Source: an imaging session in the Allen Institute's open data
# The same picture, different cells: a ring of activity in mouse visual cortex that may follow the eye

A mouse watches the same vertical stripes flash again and again. In its primary visual cortex (V1), one set of neurons answers several flashes in a row. Then, between one flash and the next, that set falls quiet and another takes over. The sets are intermingled in the tissue, but their order forms a closed ring, and activity creeps and jumps around it for the whole hour. Horizontal stripes recruit more constant sets.

The likeliest cause is sideways movement of the eye, which slides vertical stripes across the retina and leaves horizontal ones in place. That is an inference, because the available data hold no record of the eye. The cortex and the licking were measured, however. A jump around the ring comes with as much cortical activity as the stimulus change that the mouse is trained to report, yet the mouse does not report it.

## The circuit and the task

V1 receives signals from the thalamus mainly in layer 4, which feeds layers 2 and 3 above it. Many of its neurons prefer one orientation. Some, the simple cells, also need the light and dark stripes to fall in a particular place, a property called phase tuning.

This Allen Institute session followed 3,345 neurons in one adult female mouse. They lay in eight planes, each 400 µm wide, from 56 to 321 µm deep, imaged 10.7 times a second. Excitatory and inhibitory cells alike made a calcium indicator, jGCaMP8s, tethered in the cell body, so the two classes cannot be told apart. Layers were not verified. The sparse top plane is probably layer 1. Small, packed cells near 240 µm and larger ones at 321 µm hint that the planes reach layer 4 and perhaps beyond.

The mouse was at an early stage of learning to detect changes. A stationary grating appeared for 250 ms every 750 ms, 4,801 times in all. On 219 occasions it turned by a right angle. In this task a prompt lick then earns water, while a premature lick postpones the change. Each orientation came in two versions, one rotated by half a turn from the other. I call the 0° and 180° gratings vertical, following the usual convention. Only the angle was logged, so I assume that each version's stripes kept their place on the screen.

For 33 minutes the mouse worked, catching 58 of 73 changes with a median delay of 294 ms. It was impulsive, and also licked at about a quarter of unchanged flashes. Then it quit, and caught only 4 of the remaining 146 changes. Apart from a minute-long burst near the end, it seldom licked again.

The basic orientation code was as expected. Of all cells, 56% distinguished vertical from horizontal, against 0.2% by chance. A clear preference for vertical appeared in 1,044 "vertical cells" and for horizontal in 697 "horizontal cells". The population identified the orientation of every held-out flash.

## A ring hidden in the response to vertical stripes

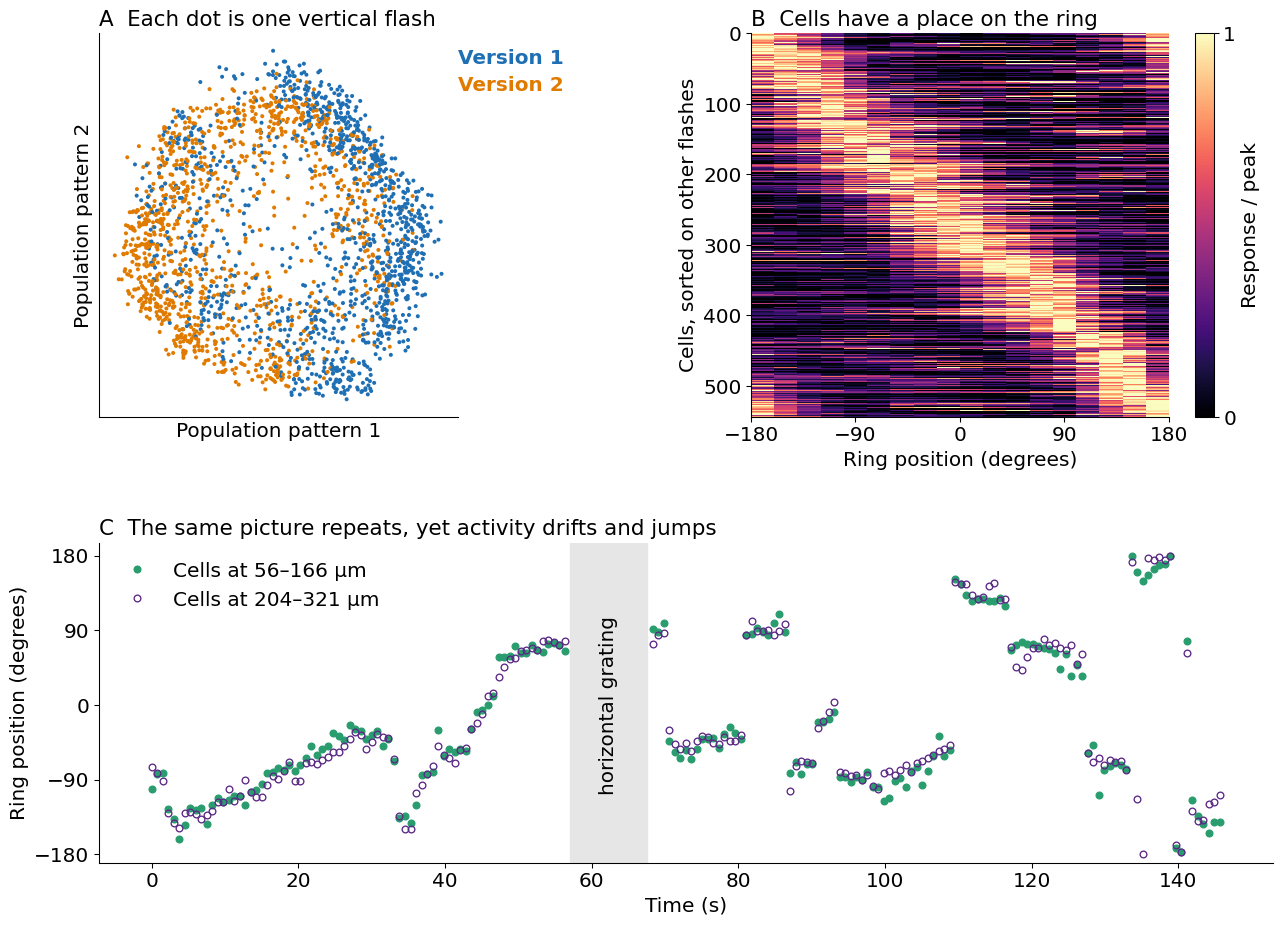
**1. Identical flashes drive different cells, in a circular order.** With overall response strength set aside, the patterns evoked by vertical flashes form a ring with a nearly empty centre (panel A). Each flash therefore has a ring position, given here in degrees around the ring and not degrees of visual angle.

Ring position mattered to 544 of the vertical cells, or 52%, in that it predicted more than a tenth of their flash-to-flash variance on held-out flashes. No cell passed this mark when the positions were shifted in time. These cells answered over about a quarter of the ring, and at the opposite side they gave only a fifth of their best response (panel B). Such tuning was commonest at 204 and 241 µm, in 65% and 70% of vertical cells, compared with about 40–50% at 85–166 µm and at 280–321 µm. Neighbouring cells preferred essentially unrelated positions.

The whole column moved together. Shallow and deep cells, read independently, agreed on the position of a single flash to a median of 10°, where chance is 90° (panel C). Usually the position barely changed between flashes. But on 187 of 2,336 repeats it jumped by more than 45°, about once every nine seconds, with a median jump of 109°. Between jumps it crept, in the same direction in 82 of 102 quiet stretches, at a median of 1.5° per second. Jumps continued after the mouse stopped licking.

**2. The ring behaves like the position of the stripes on the retina.** Stripes repeat, so sliding them by one full cycle restores the image. A population of phase-tuned cells must then trace a closed loop. Three observations fit this account.

First, the two vertical versions favoured opposite sides of the ring, as they would if rotating the grating swapped its light and dark stripes. They sat on average 178° apart, give or take about 45°. Each version nevertheless visited the whole ring.

Second, the position often survived interruptions. After up to 11 seconds of horizontal stripes, activity resumed within 30° of where it had left off, or of the opposite point if the other version returned, in 34 of 70 cases, or 49%. Flashes half a minute to five minutes apart matched this closely only 30% of the time. Something seems to have held its value while the vertical cells were quiet, and then combined with the picture on the screen.

Third, horizontal stripes were less affected. Their patterns also varied over the hour, but the population told the two horizontal versions apart on every held-out flash, and the two vertical versions on only 83%. Other work shows that head-fixed mice make rapid eye movements, called saccades, mostly along the horizontal axis (Meyer and colleagues, Current Biology, 2020; Zahler and colleagues, eLife, 2021). The jumps would then be saccades, and the creep a slow drift of the eye.

The duller explanations fit poorly. Movement of the brain under the microscope should not depend on the grating, yet the ring pattern shrank to a tenth of its size during horizontal flashes. Removing all the surrounding background fluorescence altered the positions by only 3°. Arousal could scale responses up and down, but would hardly pass them around a circle of intermingled cells.

The ring is not the whole story, though. Ring position alone could identify the vertical version on about 72% of flashes, short of the 83% achieved, so the cells carry some further clue to it.

## Stable cells that look unstable

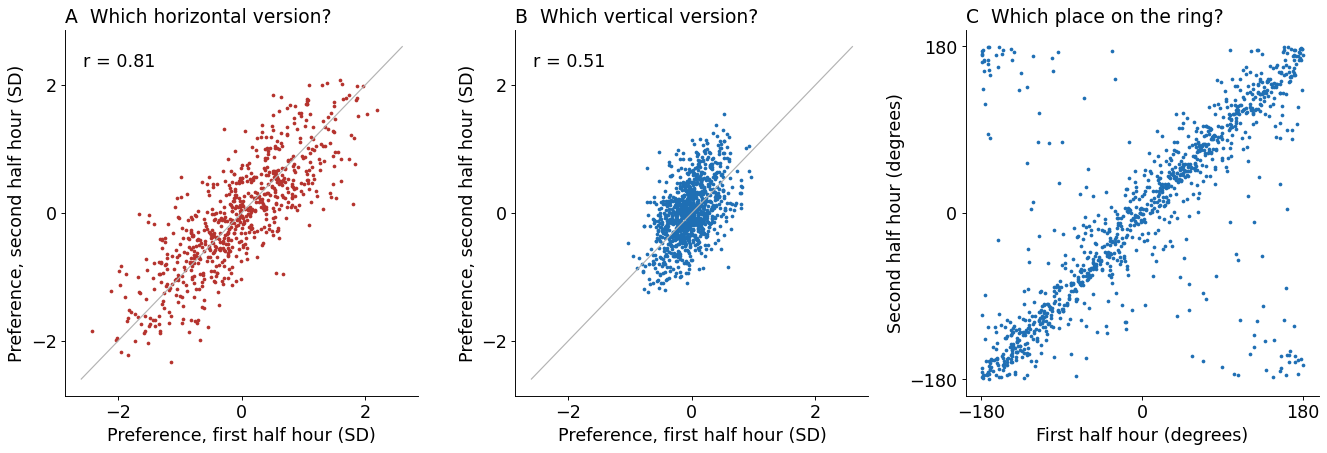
**3. Cells keep their preferences while the ring position wanders.** Orientation preference was steady, with a correlation of 0.89 across cells between the two half hours. Preference for one horizontal version over the other was nearly as steady, at 0.81 (panel A). Preference between the vertical versions was weaker and reached only 0.51 (panel B). Between ten-minute periods, its median correlation was 0.30 and was sometimes negative, compared with 0.75 for the horizontal versions.

Judged against the screen, the vertical cells seem to retune within minutes. Judged against the ring, they hardly change (panel C). Their preferred position moved by a median of 13° between half hours, and 85% stayed within 45°. Ring position, read from cells in other planes, predicted on average 16% of a vertical cell's variance across vertical flashes. The version actually on the screen predicted almost none.

Much of the apparent drift here is therefore probably a fixed receptive field receiving a shifting image. Behavioural variation is a known contributor to apparent drift in neural responses (Sadeh and Clopath, eLife, 2022). Some slow change remains unexplained: even for horizontal versions, agreement between ten-minute periods ranged from 0.57 to 0.91.

## What counts as a change

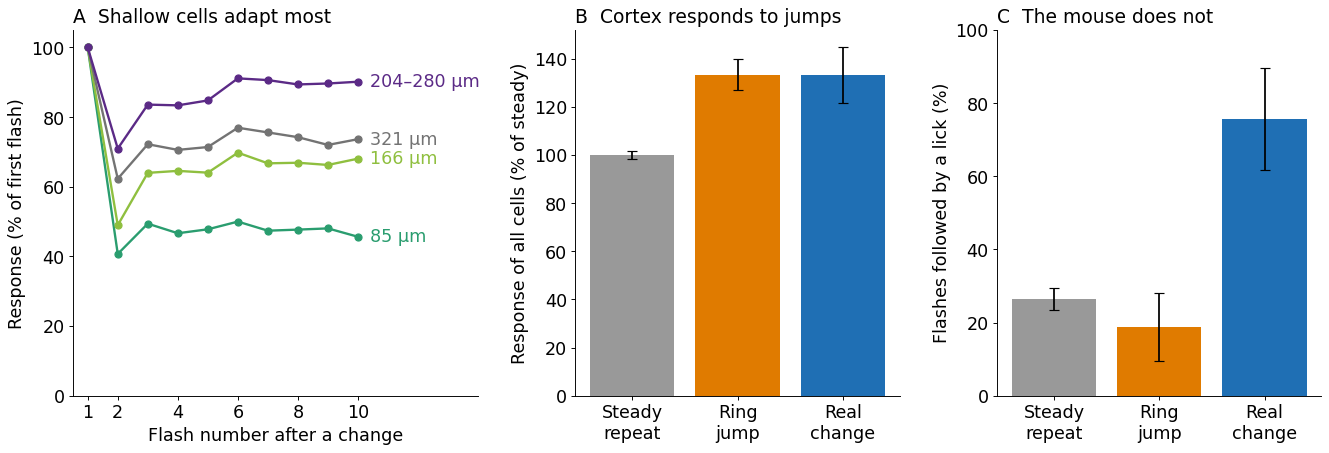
**4. Shallow cells favour the first flash, while deeper cells keep answering its repeats.** When their preferred orientation arrived, cells on average responded most to its first flash (panel A, which shows activity inferred from calcium). By the sixth to tenth flashes, cells at 85 µm gave only 48% of that first response. The figure was about 60% at 125 µm, 68% at 166 µm and 90% at 204–280 µm. It fell again to 74% at 321 µm.

The decline was not gradual. The second flash was the weakest, at 41% of the first at 85 µm and 71% at 204–280 µm, and responses then partly recovered. Cells also differed in sign. Among orientation-preferring cells down to 166 µm, 28% weakened significantly with repetition and 8% strengthened. Below that depth, 16% weakened and 18% strengthened.

The gradient persisted after the mouse quit, so it does not depend on licking or reward. Its exact size is less certain than its direction, because calcium lingers between flashes. The simple rise in fluorescence at each flash gave 39% at 85 µm and 65–75% at 204–280 µm, and by that measure only 7% of the deeper cells strengthened.

A plausible mechanism is that adaptation accumulates along the path from the input layer upward, through depressing synapses or recruited inhibition. The middle depths would then report what is on the screen and where, and the upper cells would stress what has just changed.

**5. A ring jump comes with as much activity as a real change, but the mouse ignores it.** During steady repeats, the activity patterns of successive flashes correlated at 0.45. Across a jump the correlation fell to 0.02, almost as low as the −0.06 across a real change to vertical. Total activity stood 33% above steady vertical repeats, both after a jump and after a real change (panel B; error bars are 95% intervals). The step up from the preceding flashes was smaller for jumps, about 30% against 70%, because horizontal stripes drove this patch less.

Behaviour separated the two (panel C). While working, and when it had not just licked, the mouse responded to 28 of 37 changes to vertical, or 76%. It licked after 13 of 69 jumps, or 19%, no more than the 26% after steady repeats. Differences in the time since its last lick did not account for this. It also caught 30 of 36 changes to horizontal, which stepped total activity up by only about 15%.

So at this early stage of training the mouse is not simply licking whenever this patch of V1 becomes more active or switches cells. One signal would serve it well. The pooled activity of vertical cells minus that of horizontal cells was nearly constant around the ring, and kept the correct sign through every jump. A downstream circuit that sums across phases would see only real changes. Alternatively, a copy of the eye movement command could veto the response. Both are guesses.

Much of the extra activity at a jump is probably not a response to the grating. Activity was already about 40% above normal in the blank just before a jump flash, with no such rise before a real change. The weak responses of horizontal cells also rose, by 35%. Both point to a general signal tied to movement or arousal. Newly recruited, unadapted cells may add to it, but cells gave only 21% more than usual when a large jump landed on their preferred position, which does not exceed the general rise.

## Shared rhythms, quiet cells and the blank screen

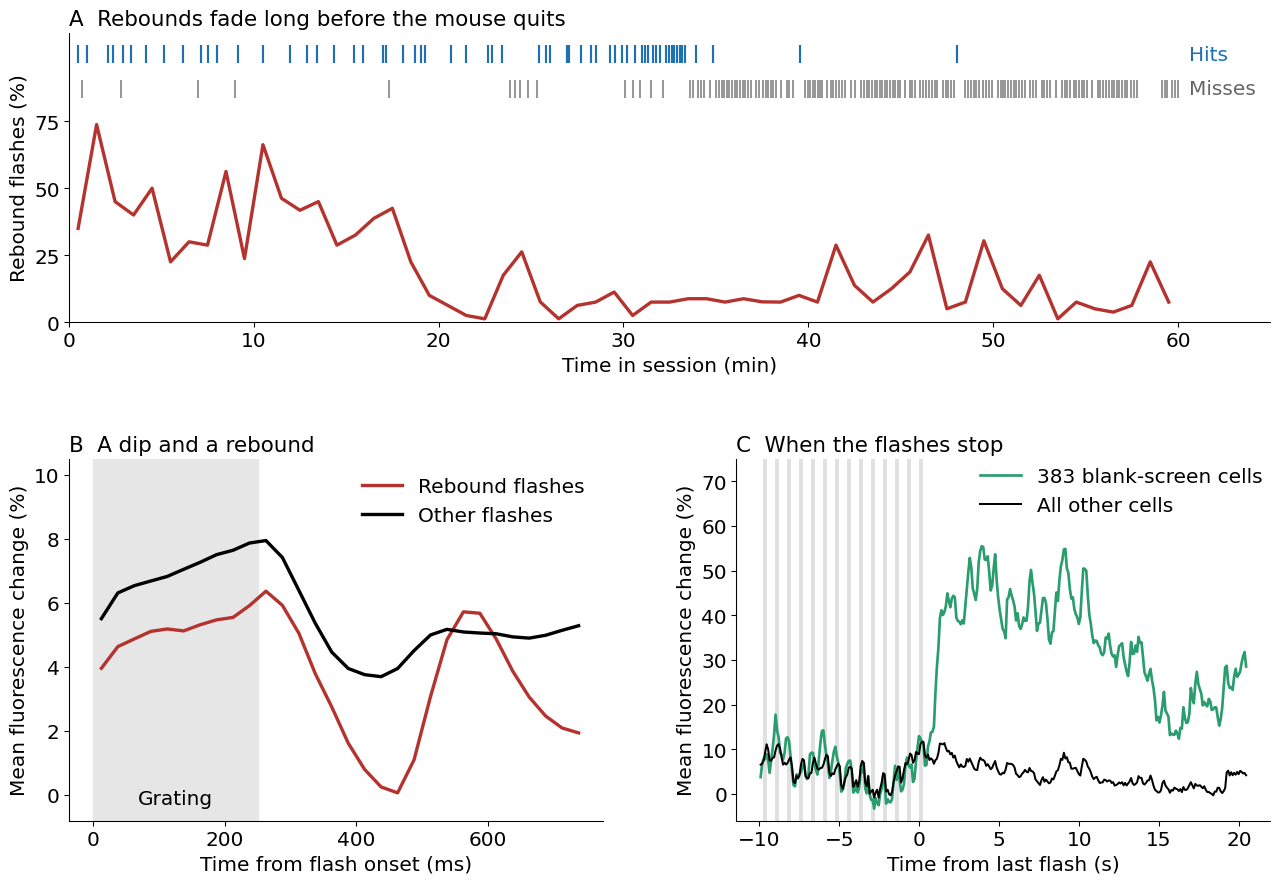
**6. The column changed state long before the mouse quit.** On a fifth of flashes, the population showed an especially strong fast fluctuation. Activity plunged to a trough about 210 ms after the grating vanished, and rebounded about 100 ms later with nothing new on the screen (panel B). These "rebound flashes" are the upper end of a continuum. Nearly all cells moved in the same direction, which argues against image motion.

Rebound flashes made up 42% of flashes in the first 18 minutes, 8% in the rest of the working period and 12% after the mouse quit (panel A). In the early period licking interrupted them: they formed 51% of flashes just before a lick and 26% just after. Within the same run of repeats, the difference between vertical and horizontal cells was 26% smaller on rebound flashes. No cost to detection was evident, though the sample is small. The mouse caught 12 of 15 changes that followed a rebound flash and 46 of the 58 others.

The 300 ms between the response peak and the rebound fits the visually evoked 3–5 Hz oscillation known to reduce V1 responses (Einstein and colleagues, Journal of Neuroscience, 2017). A similar rhythm grows with stimulus familiarity (Gao and colleagues, Journal of Neuroscience, 2021). My guess is that the early rebounds mark a mouse sitting still between licks, but no running or pupil data were available to check.

Quitting itself left little trace in the visual response. Cells preferring the new orientation responded 10% less to changes afterwards, which was not significant, and the population still identified all 157 missed gratings. While the mouse worked, the response in the first 190 ms was 34% larger on hits than on misses, but that rests on 15 misses (p = 0.03). Weak signals may explain occasional lapses. The final half hour of misses more likely reflects lost motivation.

**7. Barely responsive cells crowd the upper planes.** In 737 cells, or 22%, the identity and timing of the gratings predicted less than 1% of the variance, although many of them still followed the flashes faintly. They made up 73% of cells at 56 µm and 47% at 85–125 µm, but only 2% at 241–280 µm. With background fluorescence fully removed, the last two figures were 52% and 6%. A rise in responsiveness with depth has been reported before (O'Herron and colleagues, eNeuro, 2020).

Most of these cells showed little activity of any kind. Only 12% had a signal that persisted clearly from one image frame to the next, compared with 76% of the other cells. They were also dimmer, so weak signals may hide some responses. The probable biological reason is that upper-layer cells fire sparsely and are choosy, and these four gratings test only two orientations.

**8. One cell in nine was most active when the flashes stopped.** The recording ran on for about 20 seconds after the last grating. For 383 cells, or 11%, this was the most active stretch of the entire hour. No other stretch of equal length was the peak for more than 3% of cells. In these cells, picked for that peak, fluorescence averaged 34% above baseline, against 5% during the task. It climbed about a quarter of a second after the next flash would have been due, and stayed high for over ten seconds (panel C). The mouse had not licked for a minute.

These blank-screen cells occurred at every depth. They were not especially drawn from the barely responsive cells: they formed 12% of that group and 11% of the rest. The same cells were also raised before the first grating, at 10% above baseline against 3% for other cells, and they fell once the flashes began. Most of that early activity came in the last seven seconds, when the other cells rose too. A burst of running or arousal could therefore have contributed at either end of the session.

The simplest reading is that the train of flashes holds these cells down through inhibition, and that they escape when it ends. Inhibitory VIP neurons are known to ramp up when a familiar flash is omitted in this task (Garrett and colleagues, eLife, 2020). The present group seems too large and too deep to consist of VIP cells alone. Their activity before any grating had appeared suggests that surprise is not the whole cause.

## How far this goes

All of this comes from one hour in one mouse, so none of it can be attributed to learning. The ring, its stable cell preferences, the depth gradients and the mouse's indifference to jumps are measurements. The role of the eye is an interpretation with a direct test: horizontal pupil position, wrapped around one stripe cycle, should match the ring position flash by flash.

